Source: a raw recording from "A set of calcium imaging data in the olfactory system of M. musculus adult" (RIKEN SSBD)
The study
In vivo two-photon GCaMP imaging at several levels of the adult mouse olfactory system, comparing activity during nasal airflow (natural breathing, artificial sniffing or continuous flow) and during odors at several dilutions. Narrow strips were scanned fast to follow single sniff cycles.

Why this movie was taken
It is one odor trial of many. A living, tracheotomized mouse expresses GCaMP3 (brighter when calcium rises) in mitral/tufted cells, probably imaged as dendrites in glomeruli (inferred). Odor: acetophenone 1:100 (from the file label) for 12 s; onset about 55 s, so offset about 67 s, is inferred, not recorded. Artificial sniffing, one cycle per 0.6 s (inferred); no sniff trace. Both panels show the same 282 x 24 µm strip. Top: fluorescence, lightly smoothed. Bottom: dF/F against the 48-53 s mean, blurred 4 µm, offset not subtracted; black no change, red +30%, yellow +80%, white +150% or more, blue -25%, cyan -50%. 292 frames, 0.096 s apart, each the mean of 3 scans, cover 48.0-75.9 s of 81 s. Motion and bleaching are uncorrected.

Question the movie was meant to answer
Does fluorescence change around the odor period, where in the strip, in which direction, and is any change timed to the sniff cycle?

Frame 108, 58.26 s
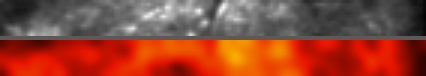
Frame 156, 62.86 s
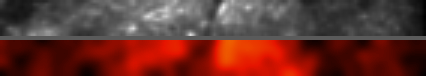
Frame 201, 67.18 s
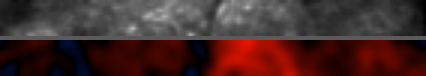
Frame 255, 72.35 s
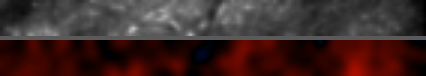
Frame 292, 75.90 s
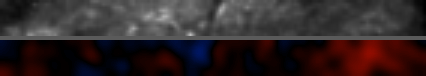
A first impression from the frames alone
Farthest tufts rise after odor offset in slow waves while their neighbours return to baseline. Seen: from about 15% at the inferred offset, this domain climbs to 20-27% between 69 and 71.5 s, falls to about 8-11% near 72.06-72.35 s, rises again to 23-24% at 73-74.6 s and falls again. At 69.48 and 70.24 s it is strongly raised while most of the strip is at or below baseline, so it follows neither the 0.6 s rhythm nor the odor-driven domains. A punctum in this domain is diffuse at 70.24 s but crisp again at 72.35, 72.64 and 75.90 s, with the signal still above baseline, so a lasting plane shift is not the whole explanation. Earlier notes found a similar rise in three repeat trials. Known: some mitral/tufted cells fire to odor decreases. Inference: an offset response, release from lateral inhibition, or a slow tissue or blood-flow change. A multi-second wave in one glomerulus-sized domain would be unusual for simple rebound.

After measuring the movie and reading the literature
A patch that brightens after the smell stops
In four of four repeats in one animal, a small patch of the mouse smell centre stayed bright or grew brighter after the inferred end of a 12-second odor, clearly within a second in three repeats and more slowly and weakly in the fourth, while neighbouring areas fell back towards where they started.

What decides the cause could not be tested: there is no clean-air trial, reference channel, other odor, sniff trace or blocker. What follows is a finding about one patch in four repeats of one odor, presumably in one animal.

Acetophenone brightens the whole strip. At the inferred offset the strong domain beyond the cleft falls back, but the farthest domain does not. In movie 20 it goes from about +27% late in the odor to +45% at 69-71.5 s, dips to +18% near 72 s and returns to +39% (gray-panel values, about twice the colour scale). The elevation is in 4 of 4 trials, in the same 56-59 um patch, a size that fits a glomerulus.

The strength varies. In movies 17-19 the raw signal jumps by 19-24% and passes its late-odor level by 67.6 s. In movie 20, the one under test, the mean jump is only 7.7%, the rise is clear only at 69 s, and the dip falls below the late-odor level. Neighbours also stay somewhat raised in movies 18 and 19.

Could the image processing or movement have made it? Averaging three scans and blurring by 4 um cannot create a seconds-long rise in one patch (inference), and the gray and colour panels agree. The excerpt ends at 75.9 s, so its full duration is unknown. The image does drift, and this is the main worry: one measure of drift has a half-time close to the patch's, and in movie 17 the waves track it. But about a quarter to 60% of that change is over before offset without a matching rise. The patch's sensitivity in that period predicts 2-12% against 33-43% observed, in 4 of 4 trials. Drift may contribute; it is unlikely to be the main cause.

The best reading is an OFF response: release from inhibition in the bulb, or recovery of the sensory neurons. Inhibition was never seen, since the patch is above baseline during odor. Drive from the valve or leftover odor stays open: the sniff component is small, but above its pre-odor value in 3 of 4 trials.

The slow waves exceed pre-odor fluctuations (24-28% against 7-14%), but their timing differs between trials and in 3 of 4 they partly follow the next domain. They are not shown to be a rhythm.

OFF responses in mitral/tufted glomeruli, with acetophenone in the odor set and release from inhibition proposed, are in print (PMC13066794); the likely source paper could not be read. This is a repeatable case of a known kind, and only the waxing and waning is left as new, weakly supported.

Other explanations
1. Focus or plane shift, about 10%. For: all 4 movies drift after odor (dy about -0.2 to -0.5 px; pattern correlation 0.985 to about 0.9). Registration half-times lag the patch in 4 of 4, but the morphology measure does not: 67.85, 67.18, 67.56, 68.04 s against 67.37, 67.65, 67.56, 67.94 s. In movie 17 the waves track drift (dy r 0.81, morphology -0.78). A motion model trained before odor over-predicted movie 20 (+47 against +36%) and half-predicted 17 (+23 against +41%); it failed in 18 and 19 (-4.5, +9.5). Against: about half the morphology change (24-61%) is done by 66.8 s without a matching far rise, and sensitivity there predicts only 2-12% of 33-43%.
2. Blood-flow or tissue change, about 5%. A sharp-edged 40-60% local rise is large for this, but there is no reference channel.
3. Valve, airflow or residual odor: about 25% of the neural cases. For: timed to inferred offset; sniff-locked amplitude in the patch is above its pre-odor value in 3 of 4 (4.1, 6.5, 3.6 against 3.6, 3.1, 1.2%) and in movie 18 equals the odor value (6.5 against 6.4). Against: the sniff component is small beside the 36-49% level; in movie 20 it is 1.3%, below null.
4. Sensory neurons recovering from receptor-level inhibition: about 25% of the neural cases. PMC8059884 found mitral/tufted suppression nearly always mirrored in glutamate input. Untested here.
5. Bleaching or scaling, under 2%: rest of the strip changes -0.4 to +9%.

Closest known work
PMC13066794 (opened in passages): nearest. Two-photon imaging of mitral/tufted dendrites in glomeruli, acetophenone among the odors; distinct glomeruli respond at offset, ON and OFF patterns are anticorrelated, OFF activity persists, release from inhibition proposed. Differs: GCaMP6f, 5 s odors, population analysis. A word search (including 'oscillat' and 'slow') showed no passage on multi-second waves in one glomerulus; the whole paper was not read. Left as new: only the waxing and waning, which does not repeat consistently here.
PMC4219419 (opened in passages): mitral cells occasionally show OFF responses; none in almost 1000 external tufted cell-odor pairs. Differs: cell-level classification.
PMC3578271 (opened in passages): OFF responses in juxtaglomerular neurons, latency following stimulus length. Differs: cell type.
PMC6397952 (opened in passages): mitral/tufted responses to concentration decreases. Differs: spikes, per sniff.
PMC8059884 (opened in passages): suppression in mitral/tufted cells mirrors suppressed input. Differs: no OFF wave in passages seen.
PMC3610170 (opened in passages): apparent offset responses in awake mice from sniff bursts. Differs: here the 1.67 Hz rhythm is fixed in every movie.
Opened but without a relevant offset passage: PMC11908152 (27), PMC8127944 (31), PMC7378796 (32), PMC5719977 (35).

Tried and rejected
Using the 67.27-67.46 s divergence as the onset of brightening: rejected, because falling neighbours contribute; raw onset is later in movie 20.
Using registration lag as proof against drift: rejected, because the morphology measure does not lag in all trials; replaced by the sensitivity test.
Motion model trained before odor: predictions -4.5 to +47%, uninformative and partly against my reading.
Sharpness as a focus index: cannot separate refocus from activity.
A wave locked to offset: correlations 0.91 to -0.56.
Waves wholly independent of neighbours: far-beyond r 0.81, 0.61, 0.77, -0.19; from 70 s 0.12, 0.66, 0.78, -0.26.
Loss of sniff-locking: above null in 3 of 4.

